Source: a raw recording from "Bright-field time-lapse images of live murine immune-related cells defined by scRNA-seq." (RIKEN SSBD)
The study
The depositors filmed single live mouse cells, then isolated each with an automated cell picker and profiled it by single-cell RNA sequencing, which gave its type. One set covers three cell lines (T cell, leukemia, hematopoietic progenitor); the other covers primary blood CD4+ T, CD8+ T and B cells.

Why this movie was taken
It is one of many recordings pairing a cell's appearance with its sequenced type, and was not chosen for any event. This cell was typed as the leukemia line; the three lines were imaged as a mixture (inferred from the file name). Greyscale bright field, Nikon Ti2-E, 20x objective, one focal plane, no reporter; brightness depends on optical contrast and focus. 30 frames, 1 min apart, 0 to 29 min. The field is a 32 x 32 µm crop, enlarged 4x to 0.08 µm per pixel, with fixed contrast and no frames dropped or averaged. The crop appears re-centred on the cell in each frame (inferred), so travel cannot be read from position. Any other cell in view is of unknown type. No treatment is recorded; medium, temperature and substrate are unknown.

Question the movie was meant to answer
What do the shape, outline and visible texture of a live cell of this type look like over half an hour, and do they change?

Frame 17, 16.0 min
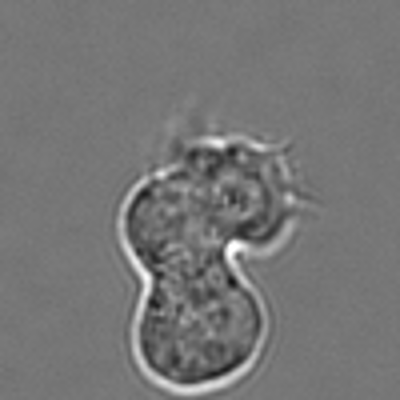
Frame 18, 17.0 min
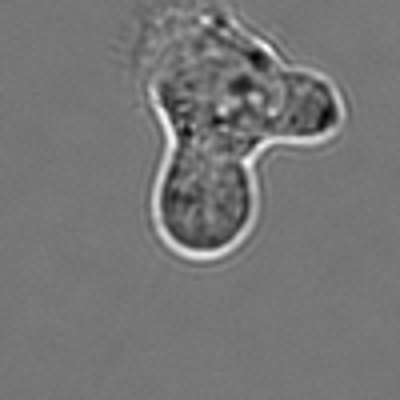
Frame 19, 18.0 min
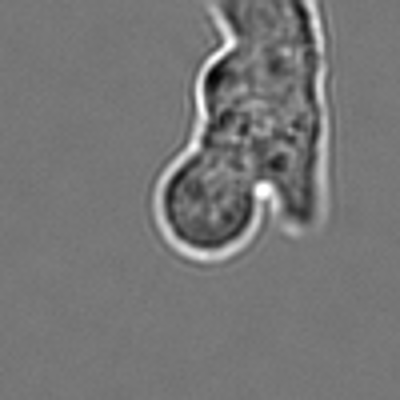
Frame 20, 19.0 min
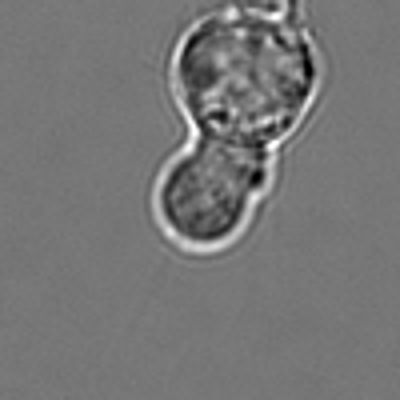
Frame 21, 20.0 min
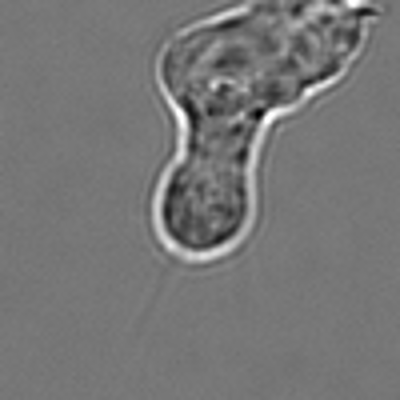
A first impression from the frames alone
The rear alternates between slow and fast minutes, suggesting a stick-slip cycle of about two minutes. Notes' measurements: the rear moves less than 2 µm in the minute to 16 min, then about 8 (17), 4 (18), 10 (19) and 3 µm (20). Later it moves about 11 (25), less than 1 (26), 7 (27), 4 (28) and 8 µm (29). Trailing lines are clear at 20 and 26 min, both slow minutes, and nearly gone at 27 min. Known: motile leukocytes can be held back by rear adhesions that release under contraction. Inference: tension may build while the front spreads and discharge by rear release. The alternation is not universal (22-25 min is a longer fast stretch), and one-minute sampling is at the limit for a two-minute cycle, so the true period may be shorter.

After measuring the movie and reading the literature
Crawling leukemia cell's rear advances in uneven steps
In one crawling mouse leukemia cell the rear advances by anything from about 1 to 11 micrometres in a minute, but the apparent two-minute slow-fast rhythm cannot be told from chance and was not found in five other cells.

The proposed two-minute cycle did not pass its test, and the proposed mechanism could not be tested. What stands is that one mouse leukemia cell, pulling a round rear lobe behind a broad, changing front, moves its rear by very uneven amounts from minute to minute.

The displacements are real. Although each crop is re-centred, a faint background pattern lets neighbouring frames be registered, and two-frame registrations agree within a pixel in this window. The rear tip moves 9.0, 4.5, 9.8, 3.0, 4.4, 8.4, 7.0, 7.1, 10.5, 1.1, 7.7, 3.9 and 8.0 µm in the minutes ending at 17 to 29. A circle fitted to the rear lobe agrees closely, and a static speck moves less than about a pixel per minute.

The rhythm is weak. Five strictly alternating steps occur in 27% of random orders. Lag-1 autocorrelation is -0.13 over all 29 steps (p 0.29). It is -0.55 in the chosen window, with uncorrected p 0.010-0.035 from two trackers, but correcting for the choice of window gives p 0.13-0.33. None of five other cells, three of the same line, shows it. This negative has limits: a clean 14-minute episode would usually be found, but one broken in the middle, as described, only 16-49% of the time.

Stick-slip is a separate claim. Trailing lines exist, and one stayed in place from 20 to 21 min, like a fibre bound to the surface. Yet lines are also visible at 22 min after an 8.4 µm step, and contrast does not follow rear movement. Whether the cell lengthens before the rear lets go cannot be measured: only three intervals have the whole cell in view. In three other leukemia cells length predicted the next rear step in one. Alternation is stronger in the rear than in the visible body (-0.55 against -0.30), which favours a rear process, but cropping confuses that comparison.

Irregular intermittent crawling is the best reading. A brief true oscillation remains possible, because mouse T cells in collagen show uropod-speed cycles of about 100 s (PMC9090490), which would alias at one frame per minute. That paper links the cycle to front widening and rear contraction; only the cell type and flat setting would be new here. Myosin-driven rear retraction is established in neutrophils (PMC3808352). The record reports no motility analysis and no paper was found. Filming every 2-5 s in a larger field would settle it.

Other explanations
1. A real but transient rhythm of rear speed, as published in T cells (about 100 s): about 20%. For: the negative autocorrelation in the window; a 100 s rhythm sampled every 60 s would alias to about 150 s, and the whole-movie peak is 2.4 min. Against: that peak has p 0.76, corrected p is 0.13-0.33, no repeat in 5 cells, and the period cannot be identified at 1-min sampling.
2. Adhesive stick-slip: under 10%; overlaps rival 1, as one possible cause of such a rhythm. Elongation before release: not testable here (3 usable intervals). Adhesion or myosin manipulation: none in the dataset. For: trailing lines exist, and one stays in place from 20 to 21 min within about 2 px, like a substrate-bound retraction fibre. Against: fibre contrast does not follow steps. In three uncropped leukemia cells, length against the next rear step is rho 0.41 (p 0.027, uncorrected, in favour), -0.33 (p 0.09) and 0.12 (p 0.54): 1 of 3.
3. Stage jitter or crop re-centring: unlikely; see excerpting below.
4. Alternating long and short frame intervals: unlikely, not excluded. The same-plate cell has equal odd/even steps (6.17/6.30 µm); this cell's are 6.60/4.76 over the movie and 4.31/8.11 in the window, so the phase changes, which fixed timing would not do. Timestamps are unavailable.
5. Rear-definition error: small at 17-29 min (circle fit agrees, mostly within 0.7 µm; 2 µm at 17 min); matters at 14-16 min.
EXCERPTING: the re-centred crop could by itself create jumps, but registration removes it; it does cut the front and, at 14-16 min, the rear. No projection or averaging is recorded. Choosing frames 17-30 afterwards, and sampling once per minute, can produce an apparent two-minute cycle.

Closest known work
Nearest: PMC9090490 (opened), mouse cytotoxic T cells in 3D collagen, lattice light-sheet at 2.5-5.6 s per frame. Same: uropod speed oscillates, cycle about 100 s, run-and-stop modes at about 150 s, front widening coupled to rear contraction. Differs: 3D matrix, primary T cells, sampling fast enough to show the period, attributed mainly to internal regulation. What would be left as new is only the cell type and flat setting, and the cycle is not established here.
PMC3808352 (passages opened): neutrophil tail retraction needs filamin-A, RhoA and myosin; no periodicity in the passages read.
PMC9395190 (passages opened): fibroblasts in cell-derived matrix, front and rear contraction cycles of about 8 min; it cites a stick-slip model. Differs in cell, matrix and period.
PMC2864235 (abstract only): amoeboid motility as alternating expansion and retraction.

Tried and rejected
Autocorrelation (whole movie, window, shuffled, window start and length free), periodogram, turning points, odd/even parity, fibre contrast against steps in and out, length before release (not testable in this cell). Other cells gave two unrelated nominal signals: a slow 29-min trend in plate9_20 (p 0.014 rear, 0.008 centroid) and a 5.8-min centroid period in plate15_94 (p 0.051); neither is a two-minute cycle. The narrow circle fit failed at 0, 12, 14 and 15 min and the wide one at 0 and 14 min; autocorrelations including those points were discarded. The first registration pass mis-set 2->3 and 28->29 min by demanding too much overlap; the second fixed 28->29 firmly and 2->3 only weakly. Whether the background belongs to camera or dish is unsettled; mostly whole-pixel shifts suggest the camera, so jitter is judged from the static spot.

